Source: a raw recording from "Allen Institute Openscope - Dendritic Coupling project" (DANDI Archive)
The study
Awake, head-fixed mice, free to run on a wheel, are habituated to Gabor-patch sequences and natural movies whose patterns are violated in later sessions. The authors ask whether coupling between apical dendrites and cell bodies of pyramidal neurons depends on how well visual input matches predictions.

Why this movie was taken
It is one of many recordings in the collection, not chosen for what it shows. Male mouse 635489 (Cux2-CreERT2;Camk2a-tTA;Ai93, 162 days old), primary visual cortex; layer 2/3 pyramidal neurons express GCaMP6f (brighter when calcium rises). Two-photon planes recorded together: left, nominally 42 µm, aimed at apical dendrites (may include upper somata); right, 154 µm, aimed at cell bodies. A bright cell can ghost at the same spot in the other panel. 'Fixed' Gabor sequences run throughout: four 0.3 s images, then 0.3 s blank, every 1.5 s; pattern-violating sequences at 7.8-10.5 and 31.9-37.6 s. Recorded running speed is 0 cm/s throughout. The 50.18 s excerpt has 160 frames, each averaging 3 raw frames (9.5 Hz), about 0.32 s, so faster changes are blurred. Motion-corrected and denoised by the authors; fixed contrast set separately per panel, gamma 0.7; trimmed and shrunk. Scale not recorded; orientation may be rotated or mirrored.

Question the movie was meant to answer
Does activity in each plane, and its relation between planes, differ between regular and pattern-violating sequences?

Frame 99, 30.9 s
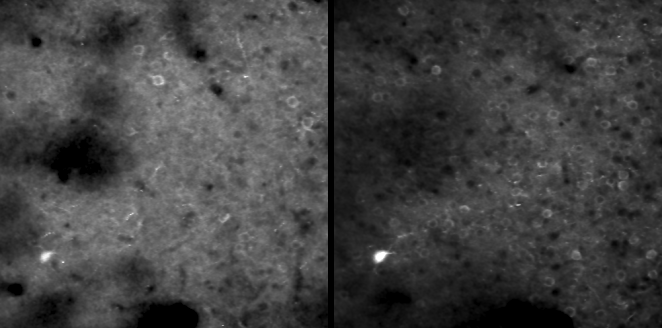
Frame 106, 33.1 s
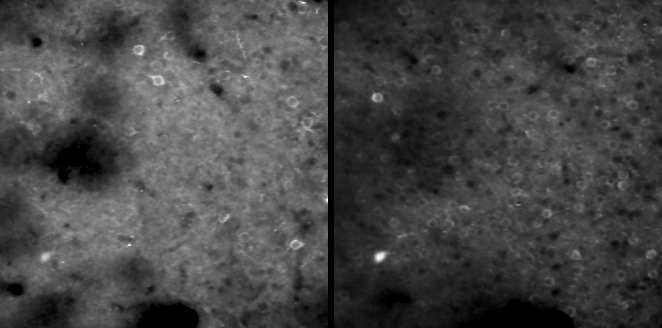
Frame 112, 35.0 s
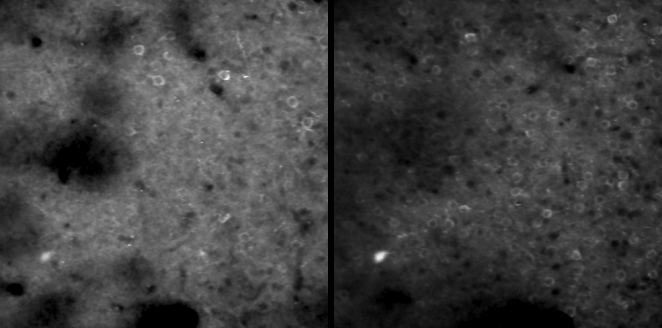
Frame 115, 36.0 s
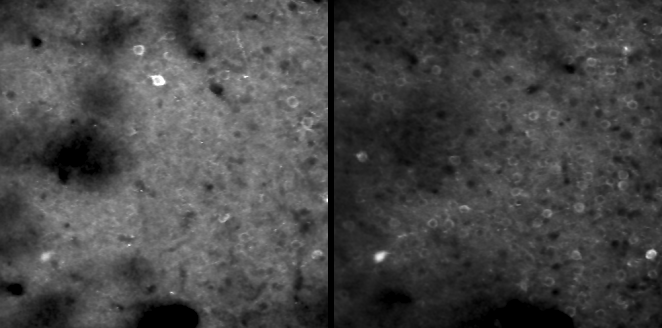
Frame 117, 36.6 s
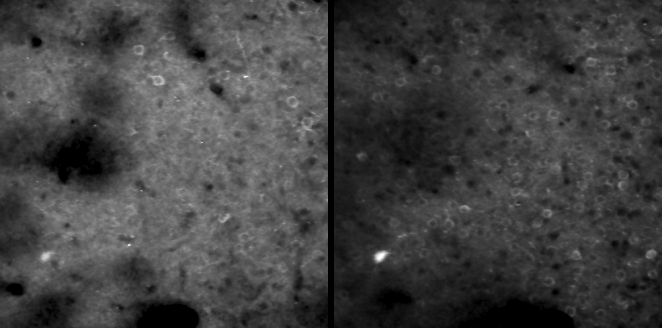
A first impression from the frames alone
An upper soma becomes reliable across the second violation. The frames show this ring bright at 31.2, 32.8-33.1, 34.4, 36.0 and 37.2 s, which is about once per 1.5 s cycle. The run covers the last regular cycle and all or nearly all of the second violation. The ring is faint in many sampled regular frames (24.3, 26.2, 27.1, 30.0, 40.1, 46.4 s), with isolated flares at 19.9, 25.6 and 48.0 s. The notes call each event sequence-locked but do not remark on the unbroken run. If real, it is a change in reliability in one cell that fits the question of the study. Against a surprise reading, the run starts one cycle before the violation and the ring is faint in sampled frames of the first violation (8.5 and 9.8 s). A slow state change is therefore equally possible (inference).

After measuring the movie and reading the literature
One cell's streak spans a violation, cause unknown
One of 221 active spots, a cell body near the brain surface, answered seven picture sequences in a row, four of them rule-breaking; because the streak began before the first violation, outlasted the last, and was absent at an earlier violation, a link to surprise is not shown.

The decisive tests cannot be run here: the session's other violation blocks, pupil and face motion, and each sequence's orientation. What can be tested gives a real streak with an unknown cause.

A superficial V1 neuron, one of 221 active ROIs, shows separate calcium transients in seven consecutive 1.5 s sequences at thresholds of 150-200, six at 300. Four of these are the second violation. Motion is at most 0.1 px and the deeper plane carries 8% of its raw signal there. Three-frame averaging would vary a constant response only between 0.39 and 0.56, so it does not create the misses. The short excerpt, with two violation blocks, could make a chance overlap look special.

The transients begin about 1.05 s after sequence onset, just after the fourth image at 0.9 s. The cell is thus sequence-driven, but timing does not separate violation from ordinary drive.

Against a violation effect: the run starts one cycle early and outlasts the block by two; the first violation drew 0/2. Reliability rises, size does not. A run this long in at least one of 221 ROIs occurs in 31% of shuffles. The hit rate over those ROIs is lower in violating cycles, 0.176 vs 0.233, and 0 of 3 other violation movies show an excess.

For a violation effect: soma B and a deeper soma also answered all four violating sequences. Five of 221 ROIs did, two of them unconvincing. At that window the count exceeds shuffles (P=0.01 with cycle order shuffled jointly); over all windows it does not (P=0.25), and the next window ties it. No clear locked run of six or more was seen in the four other movies, so the result that would have refuted the finding was not found.

In the same mouse's no-violation movie, 16 days earlier, a soma at the matching position was quiet for over 20 s and then active for 13 s. Identity is inferred, and that activity was sustained rather than once per cycle, so it shows slow switching only. Neither A nor B shows significant positive cycle-to-cycle correlation, so a slow state is not demonstrated.

Ordinary variability is the likeliest account (about 52%, inference), then a run of effective images (25%), since the predecessor study redrew orientations every sequence, then a violation effect in a few cells (18%). No paper for this dandiset was found. The nearest, PMC10860604, reports average selectivity for violating images; only the single-cell streak is left as new.

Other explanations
1. Stimulus draw (about 25%). FOR: in the predecessor study orientations were redrawn every sequence, so the run could be a run of effective images. AGAINST: 'fixed' may mean fixed orientation (undocumented); A answers D and U alike although U should be rotated by about 90 degrees. Untested.

2. Violation effect on reliability in a few cells (about 18%). FOR: 3 convincing somata at two depths are 4/4, one stopping at once; count above shuffle at that window (P=0.01). AGAINST: A starts early and outlasts it; these three cells are not 2/2 in the first violation; lower population hit rate; 0 of 3 other violation movies; P=0.25 over all windows.

3. Shared arousal or small movement (a form of the best explanation, not scored separately). FOR: three cells share the window and pupil is unknown. AGAINST: running is 0; A and B are uncorrelated over all cycles (-0.08).

4. Artefact (about 3%, remainder other). Projection: none, single planes. Averaging: three raw frames per frame, about 4.8 frames per cycle; a simulated constant response varies only from 0.39 to 0.56 of unit height, so averaging cannot create the misses. Excerpting: a 50 s clip with two violation blocks can make a chance overlap look special; this cannot be excluded. Denoising by the authors cannot be checked. Motion and crosstalk are excluded.

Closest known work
Nearest: PMC10860604 (opened in passages). Same: Gabor sequences with U images, GCaMP6f, L2/3 somata, many single ROIs differing between D-G and U-G. Differs: averages over sequences and change over days; no difference in pupil or running between D and U. Left as new: only the description of one cell's run of single-cycle responses around one violation block.

PMC10192216 (opened in passages): data descriptor; orientations redrawn each sequence.
PMC9981605 (opened in passages): unexpected gratings raise gain in V1; here size does not rise.
PMC6510533 (opened in passages): ongoing activity accounts for much of trial-to-trial variability; widefield, not single cells.
PMC11839951 (opened in passages): cortical states with mean dwell about 1.5 s alter neuronal variability; shorter than this roughly 10 s run.

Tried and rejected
A first population score used a noise estimate inflated by active cells and missed A and B; replaced by quiet-pixel noise. Summed z scores showed nothing special in the second violation. One slow decay was rejected: separate rises each cycle. Crosstalk was rejected. Two of the five 4/4 ROIs were rejected on their traces: (R 310,239) dips with a bright neighbour; (R 285,83) has no clear transients in the violation. In other3 the automatic score finds 6 ROIs with runs of 6 or more against 2.0 expected (P=0.01), but their traces are mostly drift and small wiggles, so they were not used as evidence for ordinary runs. This also shows that the automatic score passes false hits.

